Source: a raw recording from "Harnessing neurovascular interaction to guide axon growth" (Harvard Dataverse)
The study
The authors grow microvessels from human brain endothelial cells (hCMEC/D3) and brain vascular pericytes in collagen/hyaluronan gels, for spinal cord repair. One part tests vessel barrier function. No neurons are described in this assay.

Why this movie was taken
It is one of many recordings of the dextran barrier assay, at several stage positions; the collection was made to compare dye outside and inside vessels, with or without thrombin. This is an inferred pilot (device 5, about day 6); culture condition is unknown and no thrombin is mentioned. 4-kDa FITC-dextran is perfused through the gel, outside the vessels (cells and dye inferred from the paper). Grey is one 488 nm channel: GFP pericytes and diffuse dextran together; endothelial cells are unlabelled. Regions without dye would look dark; a field need not contain a lumen. Single confocal plane, 1.24 µm/pixel, 203 frames, 0 to 132.8 min, every 30 s (about 40 s from frame 128), files joined across pauses. Pump: unknown, then 1 µL/min from frame 67 and 3 µL/min from frame 128; perfusion onset unrecorded. Not registered; the view changes abruptly at frames 159, 160, 162, 163, 180, 181, 193, 194 and later, and seams are artefacts. Fixed contrast, gamma 0.7.

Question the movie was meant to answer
How does dextran fluorescence change over time and across the field during perfusion, and does it differ between the gel and any vessel interior?

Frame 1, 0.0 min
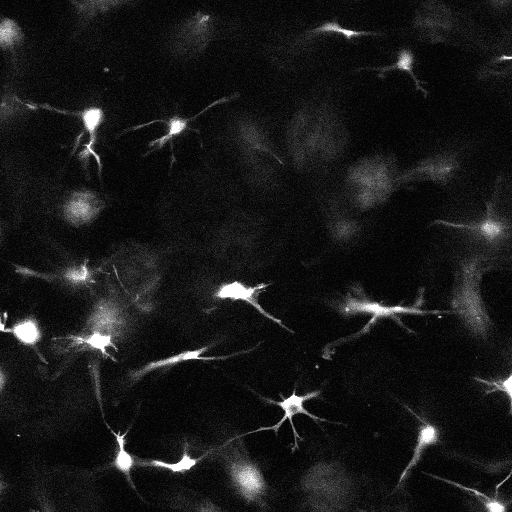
The system is a brain-microvessel culture in a soft collagen/hyaluronan gel, where human endothelial cells should assemble into tubes and pericytes should settle along them, bracing the wall and helping tighten its junctions. Only the GFP-filled pericytes show themselves here; the endothelial cells carry no label. The assay sends 4-kDa FITC-dextran through the gel outside the vessels. So small a tracer should move readily through the hydrated matrix, by flow and diffusion, while an intact endothelium should slow its entry into a lumen, leaving a darker interior.

At the start the gel between cells is nearly black, so little or no dextran has reached this plane; since the same channel carries both signals, almost all the light is probably GFP. The pericytes are spread in three dimensions, with compact bodies and thin, branching processes that probably grip matrix fibres. Some are stellate, others spindle-shaped, and a few at the lower left reach toward one another and appear to touch end to end. The hazy bodies are probably cells above or below the plane. No row of pericytes outlines an obvious tube, and without dye in the gel an unlabelled lumen would be invisible, so barrier function cannot yet be judged.

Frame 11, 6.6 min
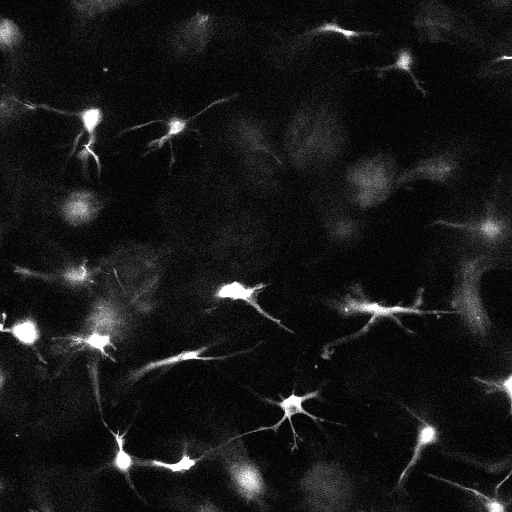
The system is close to steady: the pericytes hold their shapes and the gel has not visibly filled with dextran. The space between cells stays nearly black, with at most a trace of extra haze toward the left, too weak to call a dye front. Either perfusion has not started or the tracer has not yet reached this plane in measurable amounts. Barrier function therefore still cannot be judged.

The pericytes keep their bodies and main branches in place, including the apparent end-to-end contacts at the lower left. That is expected for cells anchored in a matrix, where remodelling of large processes usually takes longer than a few minutes. A fine, straight process among the out-of-focus cells on the left looks shorter and fainter, while a faint curved one at the lower right is a little clearer. Because cells across the field also shift slightly together, a small movement of the gel or focal plane probably explains both better than retraction and growth.

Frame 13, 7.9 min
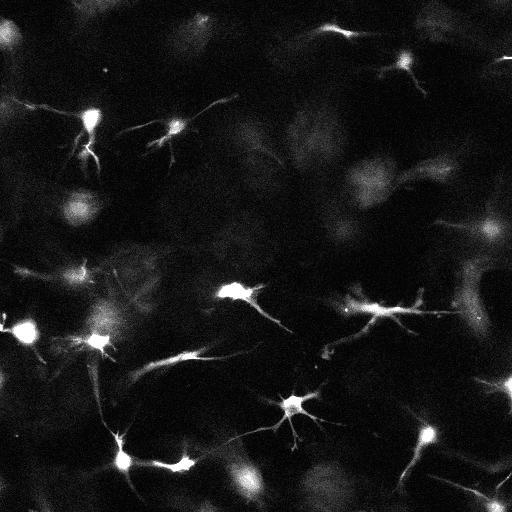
The culture stays essentially steady over this interval, about three and a half minutes once the pause in recording is counted, and the gel between the pericytes remains nearly black. No dextran front or lasting rise in the matrix is visible, so the tracer still has not reached this plane in measurable amounts and the barrier remains untested.

The pericytes keep their bodies, main branches and apparent contacts. Several of their finest processes do fade: one pointing left from the stellate cell near the top right, and the thin upper process of the spindle-shaped cell at the lower right. Others, such as the short process below the bright round cell at the left edge, become slightly clearer at the same time. Such mixed changes in separate cells, with none of the bodies moving, fit a small shift of the gel through the thin optical section better than coordinated retraction. Real remodelling of a single fine tip cannot be excluded, since pericytes can extend and withdraw thin protrusions within minutes.

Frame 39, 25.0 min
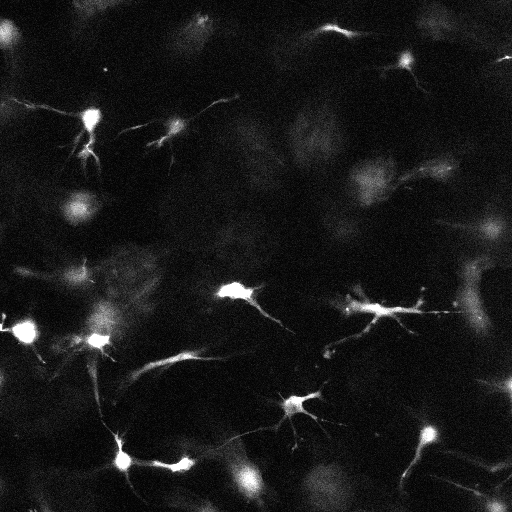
Dextran has probably begun to reach this plane. The gel still looks nearly black, but from about 16 min its background climbs steadily, by roughly 70% in the right quarter of the field and only about a tenth at the left. Neighbouring fields of the same device lighten over the same minutes, also first on their right, so arriving tracer is likelier than a local change in GFP. Perfusion was therefore probably under way before the recorded 1 µL/min period. There is no sharp front and no lumen-like space held darker than its surroundings, so the barrier remains untested.

The pericytes keep their positions and main branches, including the lower-left contacts. The clearest local change is in the large branched pericyte at centre right. Its short upper branch thins to a stalk with a separate bright spot at the tip, while its long process toward the hazy curved cell looks more beaded. Pericytes in a neighbouring field bead in the same way, so real thinning of protrusions is likely here. The spindle-shaped cell below centre loses its right tail from view as its left tail becomes clearer, and several cells along the right side dim while a blurred neighbour sharpens, so slow drift of the gel through the optical section contributes too.

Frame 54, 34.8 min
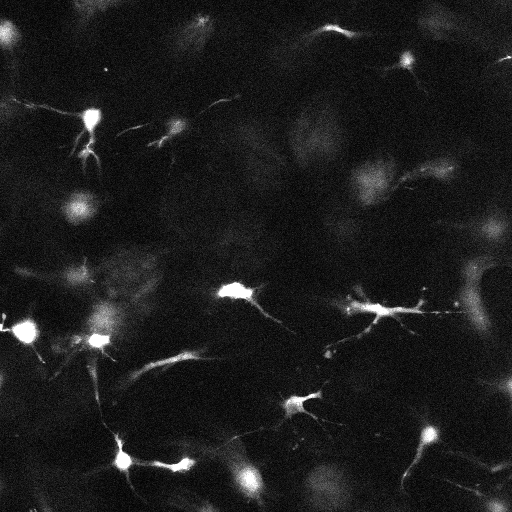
Dextran keeps arriving in this plane. The gel lightens by about half over these seven and a half minutes of recording; part of that is a sudden field-wide step near 30 min, probably detector baseline, but the rest is gradual, as expected for a small tracer spreading through hydrated matrix. The rounded space at the right edge, bordered and arched over by the hazy curved pericyte, looks dark only against that bright cell. It began darker than open gel and is now slightly lighter than it, so dye enters this space at least as readily as the matrix. That argues against a sealed lumen there, and a dye-accessible gap beside the cell is likelier. Barrier tightness still cannot be judged.

The other pericytes keep their bodies and main branches. Fine processes of the stellate cell below centre and the slender cell at upper left fade into separate segments without their tips moving inward. Focal drift could do this, and so could thinning and beading of the processes in place; both fit better than a tip drawing back toward the body.

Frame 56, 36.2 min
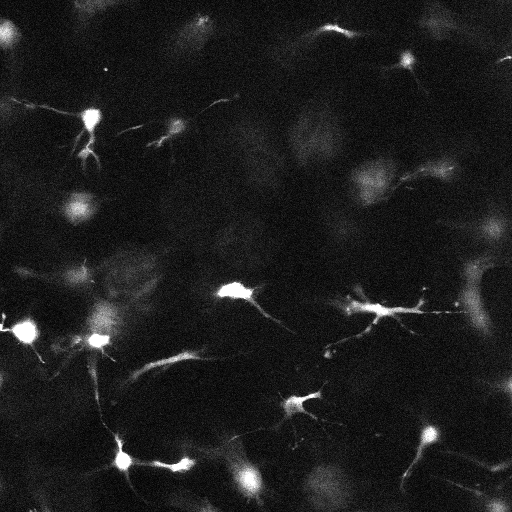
The culture is almost unchanged after this minute, apart from a very small further lightening of the gel, about 4%, in keeping with slow dextran arrival. The interval is too short to say more. A brief change of imaging depth at 35.5 min, affecting only the upper part of the field, swaps some pericytes for others and is fully undone by 36.2 min. The cells therefore did not move.

That glimpse clarifies the pericyte at the right edge. At the other depth its haze resolves into a sharp, angular cell, with one limb running down beside the dark-looking space and another crossing its top. The curved rim is thus mostly out-of-focus GFP. The pericyte could still be wrapping an unlabelled structure, but the space inside is no darker than open gel, so it shows no sign of holding dye out and a lumen remains unproven.

The spindle-shaped and stellate pericytes lower in the field keep their branches and contacts, as expected for matrix-anchored cells.

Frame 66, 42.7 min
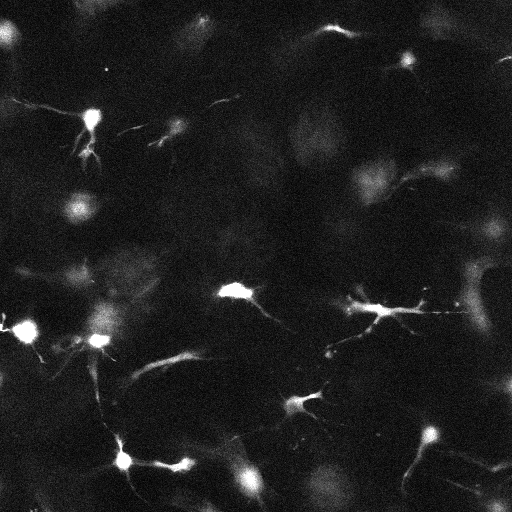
Dextran keeps entering the matrix slowly. The gel is still dark to the eye, but its background climbs by about 14% over these five minutes of recording, steadily and without a front, and neighbouring fields of the device rise over the same minutes. The left side has now drawn level with the right, which brightened first, so tracer is evening out across the field. The space beside the curved pericyte at the right edge is slightly lighter than open gel nearby, so it does not hold dye out, and the barrier remains untested. This interval ends just before the recorded switch to 1 µL/min; it gives a baseline that already contains rising dye.

The pericytes hold their bodies and lower-left contacts. Their thinnest processes fade gradually: the stellate cell below centre loses much of its long leftward process, and the slender upper-left cell keeps only the distal stretch of its right one. Because that far end stays in place, retraction, which should draw the tip inward, is unlikely. Slow focal drift, some bleaching, and thinning of the process where it lies remain possible.

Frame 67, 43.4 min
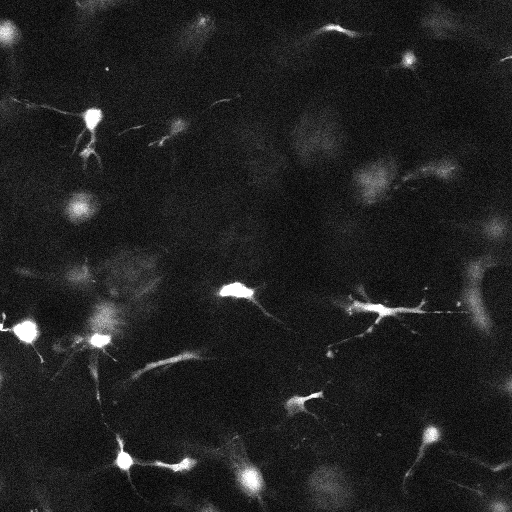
The gel between the pericytes lightens very slightly, but little of this step is convincing dextran entry. It falls at the recorded change to 1 µL/min, after a pause of about five minutes. Even the darkest spots in the field lighten by nearly the same amount, as a change in detector baseline where the files join would produce. Only a small surplus at the left could be tracer gained during the pause, in keeping with the slow rise already under way. The space beside the curved pericyte is still no darker than open gel, so the barrier remains untested.

The pericytes keep their bodies, main branches and lower-left contacts, but nearly all shift slightly to the right together, by 1 to 2 µm, so the gel or stage moved rather than the cells migrating. The stellate cell below centre loses more of its fine processes from view, while the upward processes of the bright cell to its lower left become clearer. Such opposite changes fit a small focal shift, perhaps from gel movement at the pump change, better than retraction and growth.

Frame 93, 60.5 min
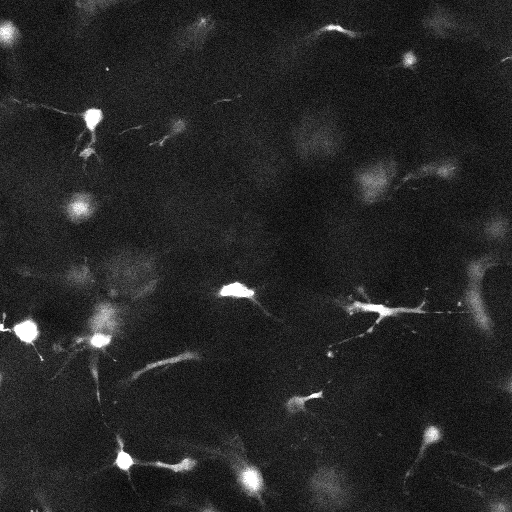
Dextran keeps seeping into this plane. Over these 13 minutes at 1 µL/min the gel lightens steadily, most at the left and lower left, while the centre right stays darker. The rise is only slightly faster than before the pump change, so the new rate brings no surge. A weak gradient without a sharp front suits a small tracer spreading by diffusion and slow flow, although shading by structures outside the plane could also darken the centre right.

A dark patch emerges between the bright left-edge cell and its hazy neighbours, now little more than half as bright as the gel at the left. It could be a vessel interior or unlabelled cells excluding dye, but the barrier cannot be judged from it. The space beside the curved pericyte at the right edge behaves oppositely: it is lighter than the nearby gel, so dye reaches it freely.

The pericytes keep their bodies and main branches. The central bright cell's tail shortens in view, the branched cell's lower arm grows beaded and other thin processes fade, through focal drift, bleaching and a brighter background, probably with real thinning in the arm, whose tip stays in place.

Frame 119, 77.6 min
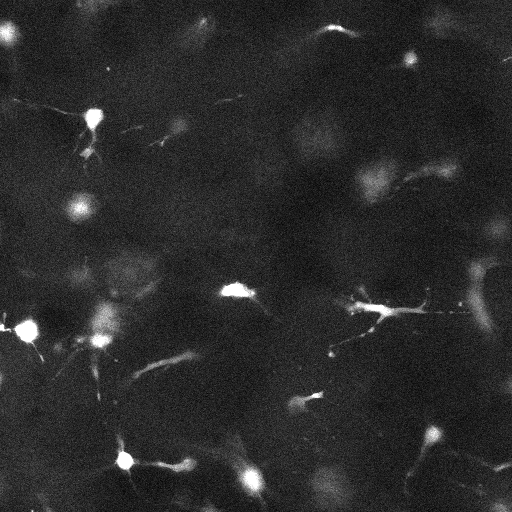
Dextran keeps accumulating in this plane at 1 µL/min. The gel brightens by about a third over these 13 minutes, at an unchanged pace and without a front, most clearly at the left and lower left, while a broad area right of centre stays dimmer. A 4-kDa dextran diffuses at about 1.3 to 1.5 × 10⁻⁶ cm²/s in water (PMC3821608), so it should cover several hundred micrometres in this time and soften such differences. The dim area instead keeps nearly the same share of the left side's brightness, so shading by something outside the plane is a fair alternative to slow filling.

The dark patch between the bright left-edge pericyte and its hazy neighbours persists at about half the brightness of the gel at the left. A dye-accessible pocket this small should equilibrate within minutes, so something there probably excludes tracer: an endothelial-lined lumen or a clump of unlabelled cells. It has no proven wall.

The pericytes stay in place. The beaded thread linking two lower-left cells fades to scattered dots without its ends pulling apart. Focal drift, bleaching and lost contrast contribute, but thinning and break-up of the thread in place is also likely; retraction is not.

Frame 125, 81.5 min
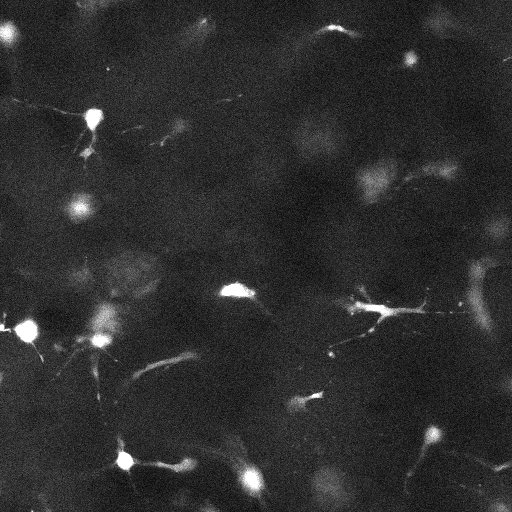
Dextran accumulation is still slow but has not stopped: over these three minutes the gel gains about 5% at its earlier steady pace, with no front. A sudden further lift across the whole field in the last frame is probably detector baseline. The left side stays brighter than the area right of centre, so tracer may not yet be evenly distributed, though uneven background or shading could contribute. This interval near the end of the 1 µL/min period is therefore a useful comparison for the coming switch to 3 µL/min.

The dark patch beside the bright left-edge pericyte keeps its extent and does not visibly fill. That fits continued exclusion of tracer by a lumen or unlabelled cells, but three minutes at such low dye cannot distinguish them or measure leakage.

The pericytes hold their bodies and main branches. Fine processes below the lower-left cell and above the bright spindle-shaped cell at the bottom become slightly clearer while the curved right-edge pericyte softens, which suggests continuing focal drift rather than remodelling.

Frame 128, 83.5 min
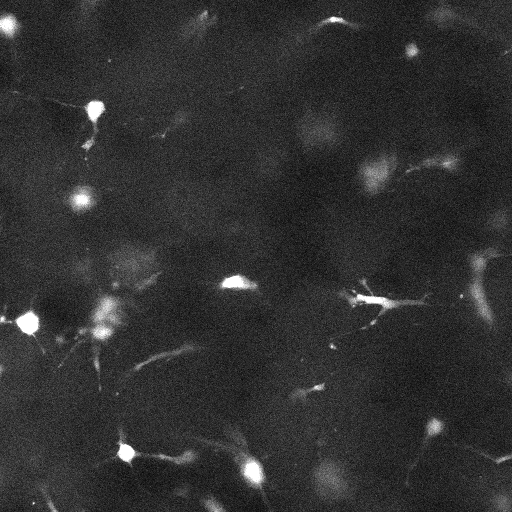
The gel gains roughly a tenth in brightness, most of it across the pause of nearly nine minutes that separates the 1 µL/min recording from the first frame at 3 µL/min. That is about what the earlier slow filling would add in the time, so dextran probably went on entering at its old pace; a simultaneous change of depth makes the exact amount uncertain. The left still looks brighter than the area right of centre.

The pericytes all shift upward together, mostly in one step of about 7 µm between 81.5 and 82.2 min, before the pause, so the gel or stage moved and the cells did not migrate. Imaging depth probably changed too. The curved right-edge pericyte and the process of a hazy cell above the large branched one sharpen, while the central cell's tail and the branched cell's long thread toward the right edge fade. Such opposite changes argue against a shared contractile response. Pressure or handling near the pump change is a possible cause.

The dark patch beside the bright left-edge pericyte survives and appears to move with its neighbours. That favours a real structure with some depth over uneven illumination, but does not distinguish a lumen from unlabelled cells.

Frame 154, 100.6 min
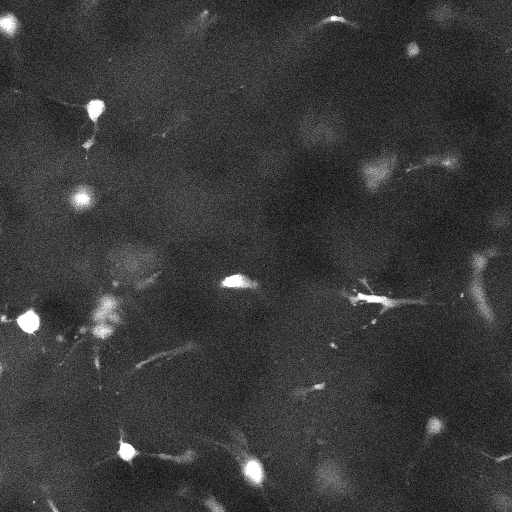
Dextran keeps accumulating through the first 17 minutes at the recorded 3 µL/min. The gel lightens gradually, by a little over a quarter, most clearly along the left and lower left, while a broad band right of centre stays dimmer. No front or abrupt rise follows the tripled pump rate, so diffusion, or a slow supply from outside this field, may limit delivery more than local flow does.

The dark patch between the bright left-edge pericyte and its hazy neighbours stands out more, but it lightens in step with the gel and holds at about half its brightness. A constant share suggests blurred light from dye above and below a dye-free object, where a slowly leaking lumen should gain on the gel. That fits exclusion by a sealed lumen or unlabelled cells, but cannot separate them. Darker areas also show beneath the lower-left pericyte's rightward process and beneath the upper-left pericyte's leftward one.

The pericytes stay anchored, but their thinnest processes mostly fade. The large branched cell's lower thread, already thin and beaded, breaks into spots while its end spot stays put. Few processes sharpen in exchange, so thinning and beading of the process itself is likely, with bleaching and lost contrast adding to it.

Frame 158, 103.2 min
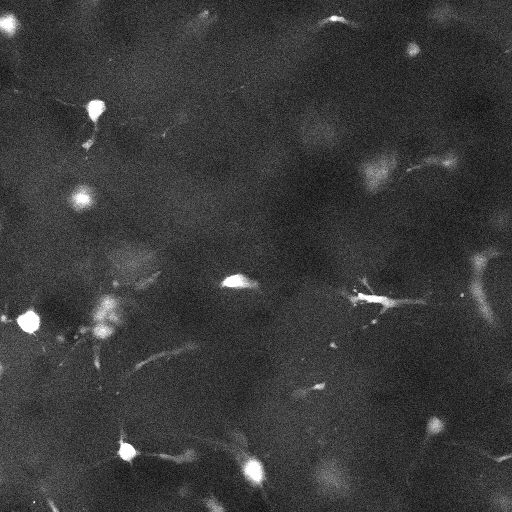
The gel gains only about 3% over these two and a half minutes at 3 µL/min, a small, even rise in keeping with the slow filling so far, and the left remains slightly brighter than the band right of centre. Tracer delivery to this plane is therefore still slow.

The dark patch beside the bright left-edge pericyte keeps its extent and its contrast with the gel, but this interval is too short and the dye too faint to separate a sealed lumen from unlabelled cells.

The pericytes keep their bodies and main branches. The upper-left cell's leftward process fades, while the thin leftward process of the bright oval cell at the bottom and that of the cell at the lower right edge become clearer, and the curved pericyte's rim sharpens. Such exchange shows that small focal shifts continue alongside any real thinning of the processes.

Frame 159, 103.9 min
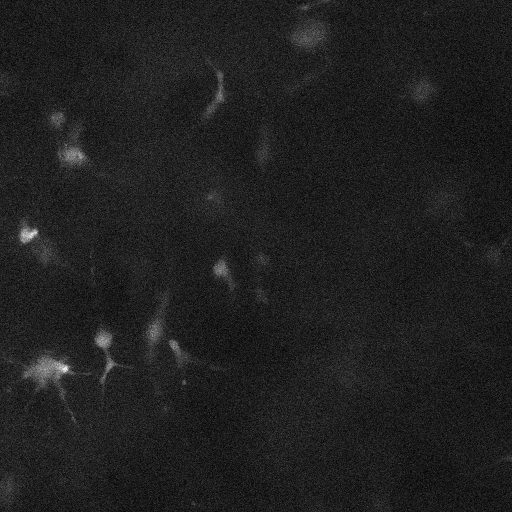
The system probably did not change here; a different part of the culture is now in view. At this known change of view, every pericyte followed so far disappears within 40 seconds and different ones take their place, far too fast for migration or remodelling. The gel is also darker, but this is not evidence that dextran washed out. In 40 seconds a 4-kDa tracer would typically diffuse only about 100 µm, too little to clear a field this wide, and the pericytes are mostly dimmer too. A deeper plane, where light is lost, would dim both, though less dye or GFP at this site is possible.

These pericytes still look matrix-anchored: one at the lower left radiates several thin processes, and a branched neighbour spreads slender arms. They lie mostly in the left half, with no clear vessel outline. The dark patch beside the former left-edge pericyte can no longer be followed, so its exclusion of tracer stays unexplained. This view needs its own dye baseline.

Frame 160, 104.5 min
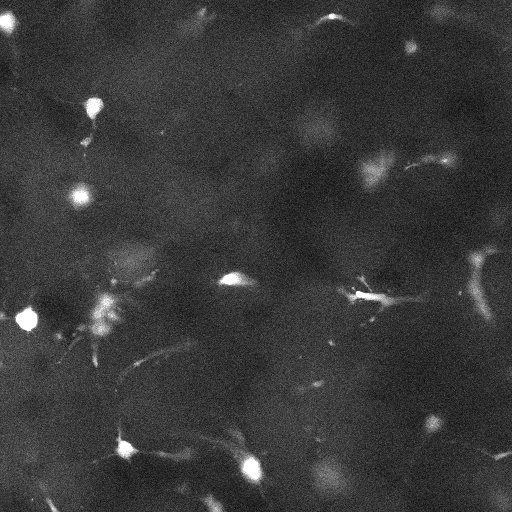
The original part of the culture is back in view, so the jump at 103.9 min was a brief imaging excursion and not a change in the system. Within 40 seconds the followed pericytes reappear in their old arrangement: the bright left-edge cell with its hazy neighbours, the large branched cell at centre right and the curved right-edge cell. They had stayed anchored in the matrix.

The gel is grey again, still a little brighter at the left than in the band right of centre. Recovery this fast and this widespread rules against dextran having washed out and refilled; the darker gel belonged to the other view, probably a deeper or dimmer plane.

The dark patch beside the left-edge pericyte is also back, contrary to my earlier note that it could no longer be followed. It still looks unfilled, as does the darker area beneath the lower-left pericyte's rightward process. Both fit tracer exclusion by a lumen or unlabelled cells, but no wall is visible and leakage cannot be judged.

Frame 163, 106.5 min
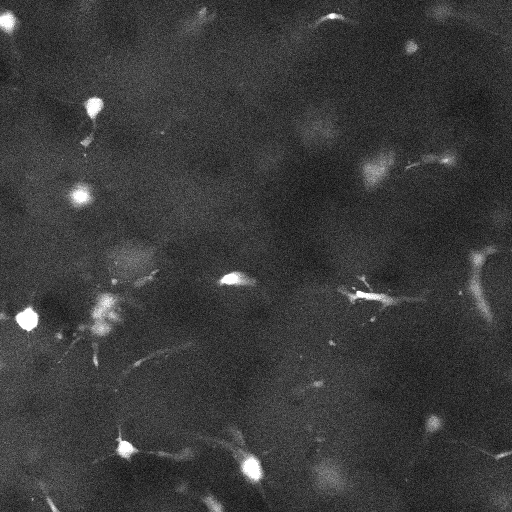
The culture did not visibly change over these two minutes, and the gel gains only 2 to 3%, in line with slow dextran entry. The dimmer view of 103.9 min returns for a single frame at 105.8 min, apparently with the same many-armed pericyte and branched neighbour, and the original pericytes are back by 106.5 min. The cells at both sites therefore stay anchored while the imaging position or depth alternates.

After the return, the gel is still slightly brighter at the left than in the band right of centre. The dark patch beside the left-edge pericyte reappears in the same place, still darker than the gel. That supports a fixed structure, but neither a lumen nor unlabelled cells can be confirmed, and the interval is too short to measure leakage.

The lower-right-edge pericyte's leftward process can be traced a little farther, and a faint thread appears below the nearby round cell. With the bodies fixed, a slightly different focus after the return probably explains this better than outgrowth.

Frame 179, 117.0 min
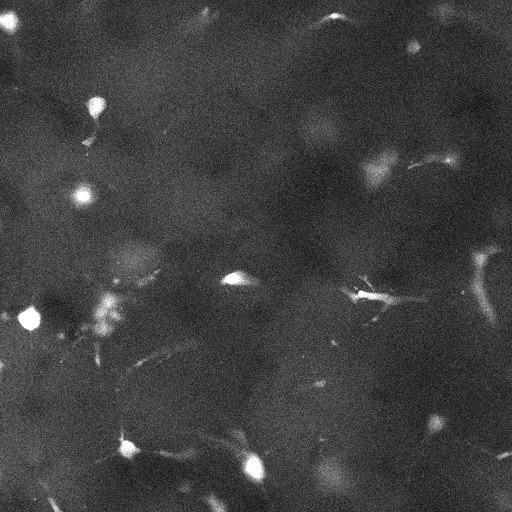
Dextran accumulates further over these twelve minutes at 3 µL/min: the gel lightens by about 14%, slowly and with no front. The gel below the large branched pericyte is now lighter than the regions on either side, so a simple left-to-right gradient does not describe the field. Local differences in matrix density, structures above or below the plane that shade or exclude dye, or out-of-focus GFP could make this patchiness.

The dark patch beside the bright left-edge pericyte and the area beneath the lower-left cell's rightward process stay darker than the gel; the patch still holds at about half its brightness. They fit a lumen or unlabelled cells excluding tracer, with no proven wall.

All the pericytes drift gradually to the right by about 3 µm, so the gel or stage moves. The branched cell's lower thread remains broken: a bead near the body and the spot at its far end persist, with no visible process joining them, while the bodies hold their form. The hazy left cell's lower-left process fades. Lost continuity with both ends fixed fits a process that has thinned and fragmented in place, although a link too faint to see against the brighter gel cannot be excluded.

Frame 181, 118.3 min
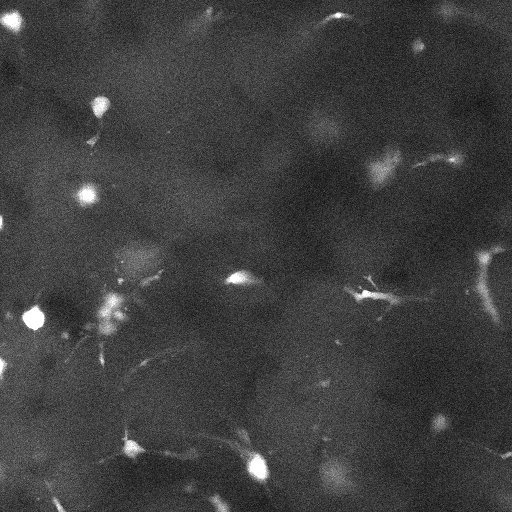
The culture did not visibly change over these two minutes or so, which include a short pause, and the gel gains no measurable dextran. The darker view returns for one frame at 117.7 min, with a sharp, many-armed pericyte, and the familiar cells are back by 118.3 min, so neither migration nor washout of dye is involved.

After the return, all the pericytes sit about 5 µm farther right, bringing parts of cells at the left edge into view. The plane has probably changed a little too: the hazy left cell's lower-left process, which faded by 117.0 min, is traceable again, and the curved right-edge pericyte sharpens, while the large branched cell's remaining bead dims. This exchange supports focal shift over withdrawal and regrowth.

The dark patch beside the bright left-edge pericyte stays at about half the brightness of the gel and moves with its neighbours. A smaller dark pocket is now clearer above the branched cell's body. Unlabelled cells excluding tracer could explain both, but a lumen remains possible at the first; neither shows a wall, so barrier function stays untested.

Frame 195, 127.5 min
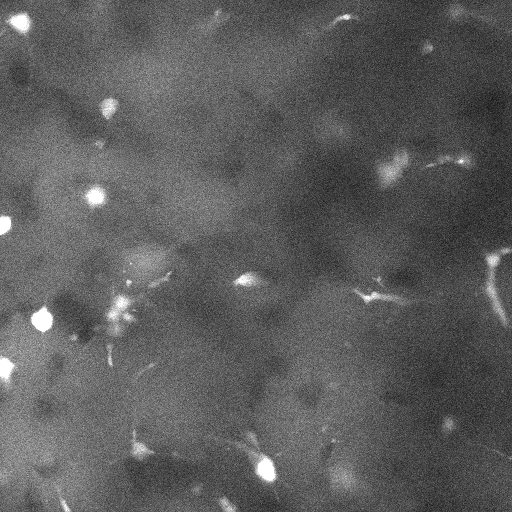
Dextran now enters this plane much faster. From about 120 min the gel's rate of brightening climbs roughly tenfold; the left quarter nearly doubles while the right gains about half, and the right edge starts some four minutes after the left. Neighbouring fields speed up at the same time. Most pericyte bodies do not brighten with the gel and some dim, so a rise in detection gain is unlikely. A new pulse of tracer probably sweeps in from the left, about 40 minutes after the change to 3 µL/min.

As the matrix fills, the dark patch beside the bright left-edge pericyte, about 50 µm across, lightens in step and stays at half the gel's brightness. Small rounded pockets of roughly cell-body size emerge elsewhere, probably unlabelled endothelial cells excluding dye. A darker diagonal band at the upper left, about 40 µm wide, is more vessel-like: a pericyte body sits at its end, and that cell's process ran along its edge before fading. No endothelial wall is identified, so tightness remains unmeasured.

At 126.2 min a brief depth change swaps most pericytes; it is undone by 127.5 min. The pericytes stay anchored while drifting rightward together; their fading fine processes reflect focal drift, lost contrast and probably real thinning.

